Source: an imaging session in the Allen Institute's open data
# After the picture has gone: a sparse, three-part visual response in layer 2/3 of a passively watching mouse

In this patch of mouse visual cortex, many of the cells that tell pictures apart do their firing when the screen is blank. Of 108 picture-selective neurons, 43 were most active after their preferred picture had disappeared. Some answered its removal at once. A few waited a fifth of a second or more and then fired into the grey interval. Only the cells that fired during the picture clearly cared, as a group, whether it had just changed.

Much of the response came from a few neurons, and its quality depended on what the mouse was doing. This animal ran in short bursts for most of the session. Within about half a second of a start or stop, the cells switched between a nearly perfect report of the picture and a much poorer one.

## The circuit and the experiment

Excitatory neurons in layer 2/3 of primary visual cortex receive visual input largely through layer 4 and pass their output to higher visual areas. Local inhibitory cells keep most of them quiet most of the time, and signals related to movement and arousal adjust how readily they fire.

The Allen Institute imaged 245 of these neurons, 175 µm deep, in a field of about 350 by 400 µm in a four-month-old female mouse, head-fixed on a running disc. The cells made the calcium indicator GCaMP6f and were imaged 31 times a second. "Activity" below means the summed size of detected calcium events. These mostly reflect bursts of spikes, so a cell that looks silent may still fire single spikes.

The mouse had been trained to lick for water when a repeatedly flashed photograph changed, and had seen the same eight photographs in 14 earlier sessions. This was its first passive session, with the spout withdrawn and no reward. For an hour, pictures appeared for 0.25 s, separated by 0.5 s of grey. The picture changed 350 times, and 189 flashes were omitted. Five minutes of grey screen came before and after, followed by ten showings of a 30-second film.

The mouse ran for 54% of the picture hour, in about 300 bouts, typically lasting 6 s at around 40 cm/s. Every measurement here comes from this one session in one animal.

## 1. Different cells report the picture, its removal and its aftermath

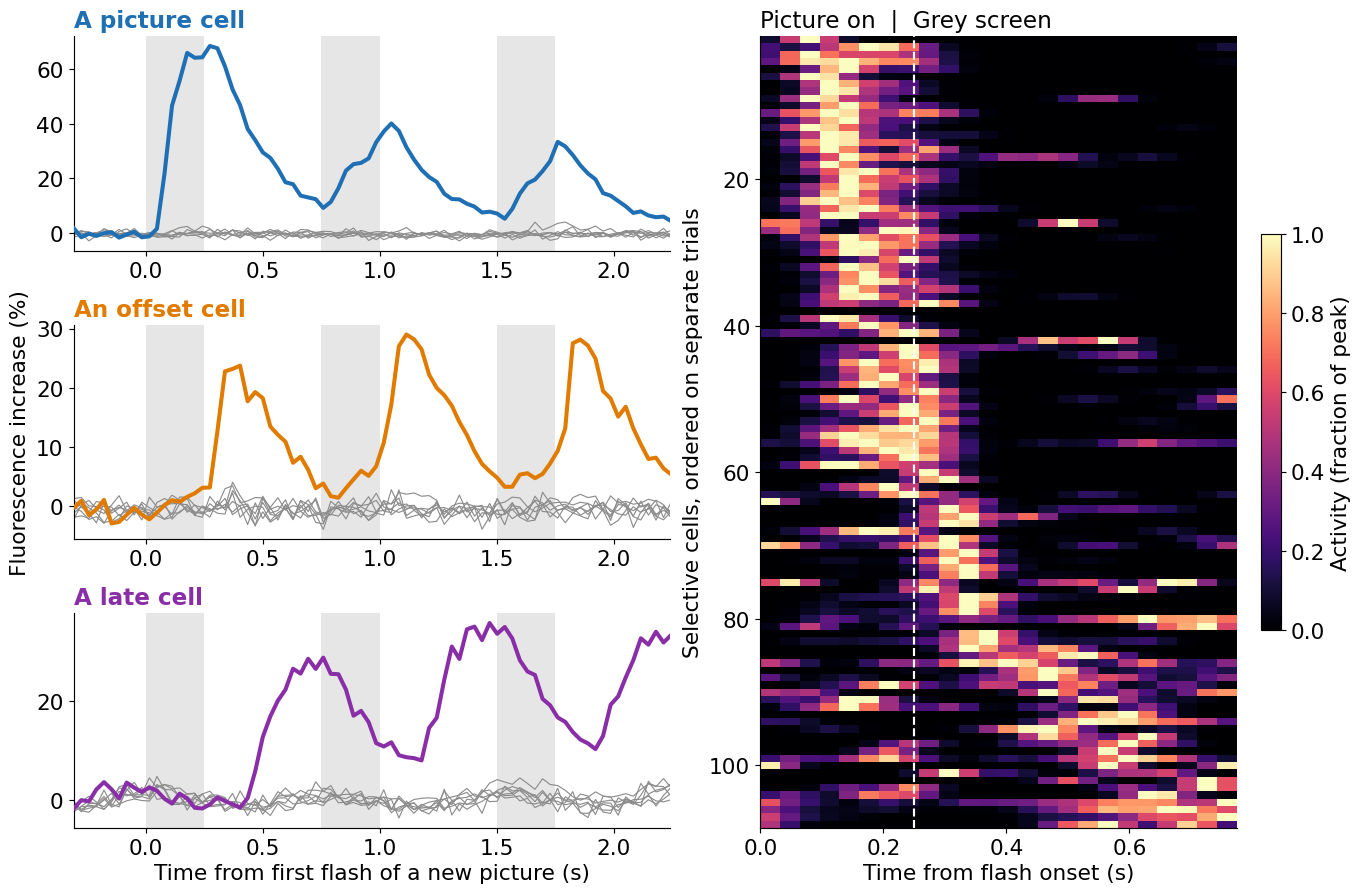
*Left: three strong cells after a change to their preferred picture (colour) or to each of the other seven (grey lines). Shading marks the flashes. Right: the timing of all 108 selective cells for their preferred picture.*

Of the 245 cells, 108 (44%) distinguished among the pictures by a strict standard; looser ones admit about 140 to 150. Their timing sorted them into three groups.

Sixty-five "picture cells" fired while the picture was on, peaking at a median of 0.15 s after it appeared. Twenty-three "offset cells" peaked at 0.34 s, just after it vanished. The five strongest of these rose 35 to 70 ms after the picture ended, about as promptly as the fastest picture cells followed its start. Twenty "late cells" peaked at 0.60 s, well into the grey. The boundaries are conveniences, since some cells straddle them, but timing was a dependable trait: 86% of cells, and about 70% of late cells, fell into the same group in two separate halves of the trials.

The late cells were the least expected. The clearest stayed silent through its preferred picture, began to rise about 0.2 s after the screen went grey, and fell silent again at the next flash. It did this from the very first flash of that picture, so it needed no run of repeats to build an expectation. The surrounding mesh of axons and dendrites, the neuropil, was dimming at that time and cannot have supplied the signal. Only three late cells were strong, however. The others fired rarely, and their individual assignments are less secure.

The offset cells probably respond to the return to grey as a visual event, because removing a picture reverses every local brightness step that showing it produced. Late firing needs something slower. Funayama and colleagues (2015, PLoS Biology) found that a very brief grating causes a delayed, orientation-selective depolarization in mouse visual cortex, starting hundreds of milliseconds later. But they saw no clear late wave after flashes longer than 0.2 s, so the mechanism here may differ. A slow rebound from inhibition or a retinal afterimage would also fit.

## 2. Only the first wave clearly signals a change

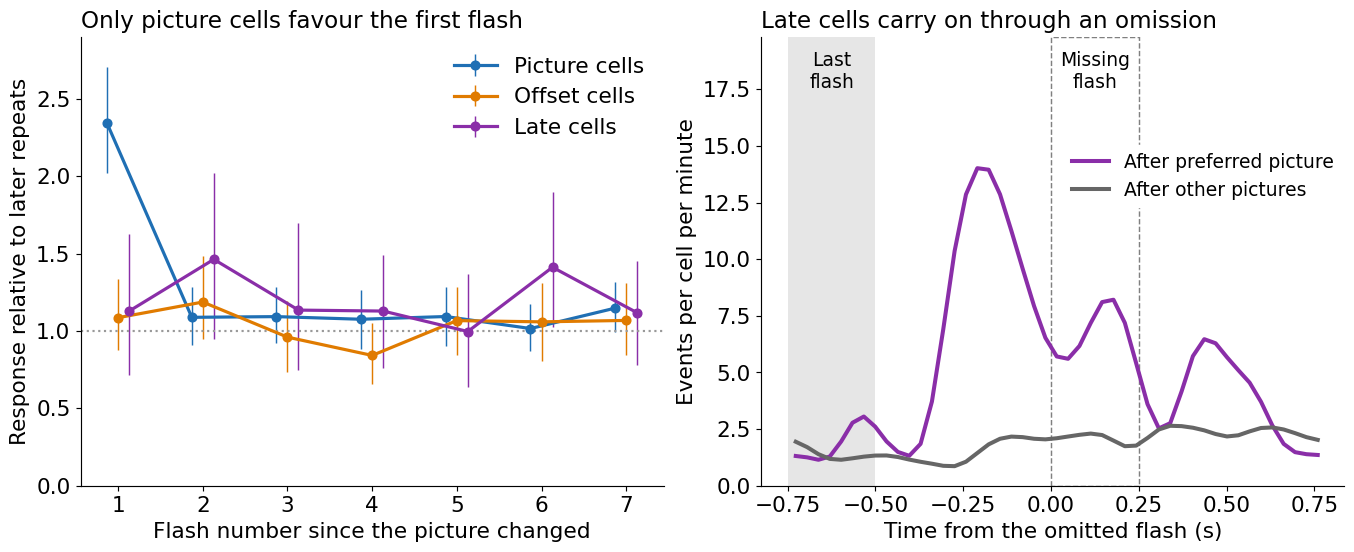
*Left: each group's response to its preferred pictures, relative to the fifth and later flashes, with 95% intervals. Right: late cells around an omitted flash.*

Picture cells responded 2.3 times as strongly to the first flash after a change as to later repeats (95% interval 2.0 to 2.7), and 47 of the 65 leaned this way. The decline took a single step, leaving the second flash at only 1.1 times the settled level. The first-flash advantage appeared both during running (2.5 times) and at rest (2.0 times), with no reward on offer. It recovered slowly: after an omission had stretched the grey interval to 1.25 s, the response was only about 1.2 times the settled level.

Offset cells and late cells showed no clear advantage overall. Their ratios were both 1.1, with intervals of 0.9 to 1.3 and 0.7 to 1.7. Counting all fluorescence changes, including those too small to register as events, shrank the picture cells' ratio to 1.5 and put the other two groups at 0.9. The size of the effect thus depends on the measure, but the contrast between groups holds.

Adaptation is the expected explanation for the picture cells. Hu and colleagues (2021, PLoS Computational Biology) found that a model with depressing synapses matched neural responses and mouse errors in this task better than one with persistent firing. This session adds that adaptation is uneven across the response. The early part carries both identity and recent history, while the later parts carry identity with less regard for repetition. One guess is that offset and late firing depend on a balance of excitation and inhibition that adapt together and cancel.

## 3. Late cells hold a weak trace of the picture for about a second

Omitted flashes showed how long the late activity lasts when nothing interrupts it. In the ordinary grey interval, late cells were about eight times as active after their preferred picture as after the others. Between 0.5 and 1.0 s after the picture had ended, a period that includes the missing flash, they still fired 3.1 times as often. That held without the three strongest cells, but rests on only about 25 events after preferred pictures. Beyond one second, the ratio fell to 1.5 and could not be told from chance.

The trace is too sparse to make a dependable memory in this sample of cells. Events late in an ordinary grey interval identified the preceding picture on 22% of trials, against 12.5% by chance and 50% for events during the picture. Its decay suggests a fading after-effect of the stimulus.

The population as a whole ignored the omission, staying at 1.1 times its usual late-interval activity. One cell stood out. It fired on 22% of omissions, against 4% of normal flash cycles and 3% of equal stretches of prolonged grey. It did so after any of the eight pictures, typically 0.34 s after the flash was due. Inhibitory VIP cells are known to ramp up during omissions of familiar pictures (Garrett and colleagues, 2020, eLife), and they might release such a cell from inhibition. Its firing need not imply a prediction: it was already ramping up late in ordinary grey intervals, until the next flash cut it off.

## 4. Ten cells identify the picture nearly as well as all 245

On an average flash and its following grey interval, only about three of the 245 cells produced a detectable event. Thirty cells supplied half of the hour's activity. The median selective cell answered just 4 to 5% of the flashes of its preferred picture.

Ten cells produced events on more than a quarter of their preferred flashes, or on 50 to 76% if smaller calcium rises are counted. Six were picture cells, three were offset cells and one was a late cell. Between them they covered all eight pictures, and six gave about 95% or more of their activity to a single picture.

The fluorescence of the whole population identified the picture on 87% of single flashes that had been set aside for testing. These ten cells alone achieved 79%. Identity was not confined to them, however. The remaining 235 together achieved 65%, and even the neuropil well away from the ten achieved 64%.

Yoshida and Ohki (2020, Nature Communications) likewise found that a small number of highly responsive neurons represent each natural image. The probable mechanism is a high firing threshold under strong inhibition, which lets a cell fire reliably only when a picture closely matches its inputs.

## 5. Running sharpens the report within half a second

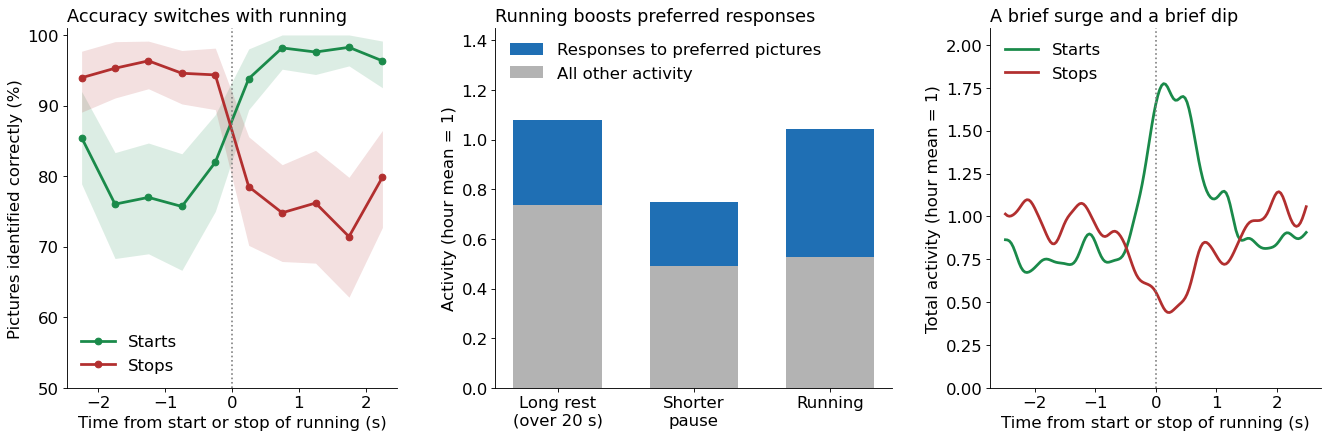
*Left: how often the population identified the picture around starts and stops, with 95% intervals. Middle: the sources of activity in each state. Right: total activity around starts and stops.*

The population identified the picture on 97% of flashes during running and on 74% when the mouse stood still. Yet total activity was only 15% higher during running. Selective cells responded 1.8 times as strongly to their preferred pictures, and these responses rose from a third of all activity to half.

All other activity together fell by 15%, but the fall vanished without two cells that fired almost only at rest. It also depended on long rests, which had a busier background. Compared with pauses shorter than 20 s, running doubled the preferred responses and left other activity about unchanged. The sharper report thus came with a stronger signal and needed no general quieting.

The switch was fast in both directions. Accuracy reached 94% in the first half second of a run and dropped to 79% in the first half second of a stop. A pause of a second or two was as costly as a long rest. The pupil changed more gradually, reaching its widest 1.3 s after a start and its narrowest about 1.5 s after a stop.

The gap remained when pupil size was similar in the two states (96% against 77%) and when eye position was similar (98% against 72%). Nor did rest simply use a different code. A readout tuned only to resting responses still did better on running flashes (94%) than on resting ones (73%).

Starting to run also had a separate, brief effect. Total activity rose 2.1-fold for about three quarters of a second and was back to 1.2-fold after two seconds. A similar surge occurred on the grey screen (1.8-fold, from only 35 starts). Most starts came with a rapid eye movement, and such movements in mid-run raised activity 1.3-fold by themselves, so part of the surge may come from the eyes. Stopping brought a brief dip of about 40%.

Better coding during locomotion is established, and Christensen and Pillow (2022, Nature Communications) attributed it to more reliable single-cell responses. The speed seen here points to a fast signal tied to movement. Acetylcholine, release from inhibition through VIP cells, and changes in the thalamus are all candidates that this recording cannot separate.

## 6. A film drives the same patch three times harder, led by other cells

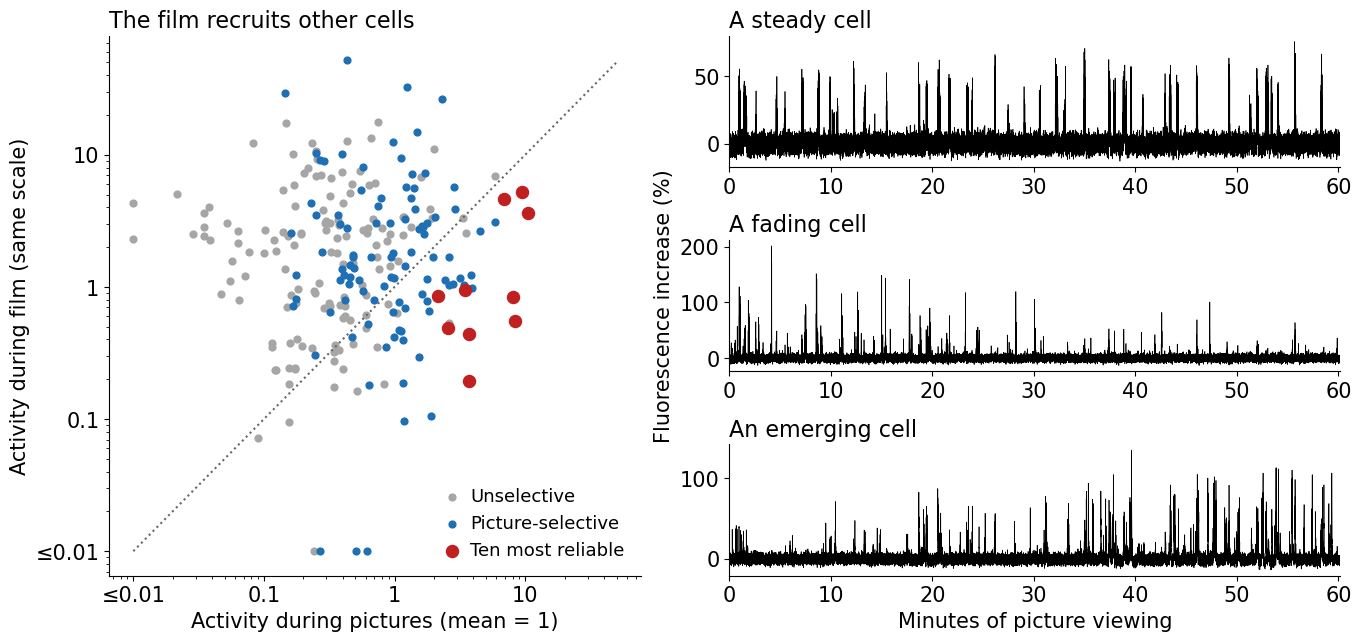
*Left: each cell's activity during the pictures and the film; the dotted line marks equality. Right: three selective cells across the picture hour.*

The quietness of this cortex belonged partly to the stimulus. The film, always shown last, evoked 3.3 times the mean activity of the picture hour. The excess remained during running, at rest and at matched pupil size. The film evoked 2.3 times the activity during the flashes themselves, but only 1.4 times that during the first flash after a change, so adaptation to repeated pictures probably explains part of the gap.

A cell's activity during the pictures said nothing about its activity during the film (rank correlation 0.03), whereas two successive five-minute stretches of pictures agreed well (0.69). The film drove 117 cells repeatably. Fifty of them were also picture-selective, almost exactly the 52 expected by chance. All ten of the most reliable picture-coding cells became less active, and their share of the population's activity fell from 24% to 2%. The film had its own leading minority, with 31 cells supplying half the activity.

The dominant cells were probably specialists whose features happened to be on the screen, and the film offers motion and many more patterns. Familiarity may also have thinned the picture responses, as Garrett and colleagues found sparser responses to familiar than to novel pictures. One caution is that cells were found through their activity, so neurons silent under both stimuli are under-counted, which makes the two sets look more independent.

## 7. Spontaneous activity resembles the gaps between pictures

On the prolonged grey screen the cells were very quiet, and 59 produced no event in ten minutes. The late cells were the most active group, with a median of 1.1 events per minute, against 0.2 for picture cells and 0.1 for offset cells, though spontaneous firing itself makes a cell likelier to count as late. Across all cells, spontaneous activity predicted activity late in the grey interval (rank correlation 0.58) much better than activity during the picture (0.20). There were exceptions, and the most spontaneously active neuron of all was a picture cell.

Late cells were doing more than resuming their background firing. After other pictures they returned to about their spontaneous level, but after the preferred picture they reached about seven times that level. A plausible reading is that they rest near threshold, are held down during each flash, and need only a small selective after-effect to fire.

Cells that preferred the same picture showed essentially no private co-activation on the grey screen, with correlations within 0.005 of zero once the fluctuation common to all cells was set aside. There was no sign here of picture ensembles replaying, although so few events make this a weak test. Spontaneous activity did double from before the picture hour to after it, both during running and at rest. The pupil had also widened, so rising arousal is as likely a cause as the pictures.

Two unusual cells followed the animal's condition. One almost never fired during running and produced 71% of its activity in the 9% of the hour when the pupil was most constricted. The other produced 52% of its activity in a single four-minute spell when the mouse barely ran and the pupil was mostly untrackable, perhaps through squinting or grooming.

## 8. Preferences hold while some cells fade and others emerge

Among the 23 cells that answered more than a tenth of their preferred flashes, 22 kept the same favourite picture in both halves of the hour. Among all 108 selective cells, 69 did. Interleaved trials, which leave no room for slow change, gave 78, so most apparent switching reflects rare firing.

Response strength was less stable. Beyond what running explained, nine selective cells weakened over the hour and four strengthened. One picture cell answered 32% of its preferred flashes in the first quarter of an hour and 6% in the last. One late cell went from 4% to 25%. The resting brightness of all 13 changed by 5% or less, but resting cells barely differed from their background, so a small shift of focus remains possible. Total activity in the second half was 98% of that in the first.

The population's message largely survived. A readout fixed in the first quarter of an hour identified 95%, 96% and 87% of running flashes in the following quarters. Slow changes in excitability on top of stable input connections would produce this pattern, with cells keeping what they prefer while changing how much they contribute. But the pupil's radius grew by 17% over the hour and gaze shifted slightly, so these changes need not reflect learning.

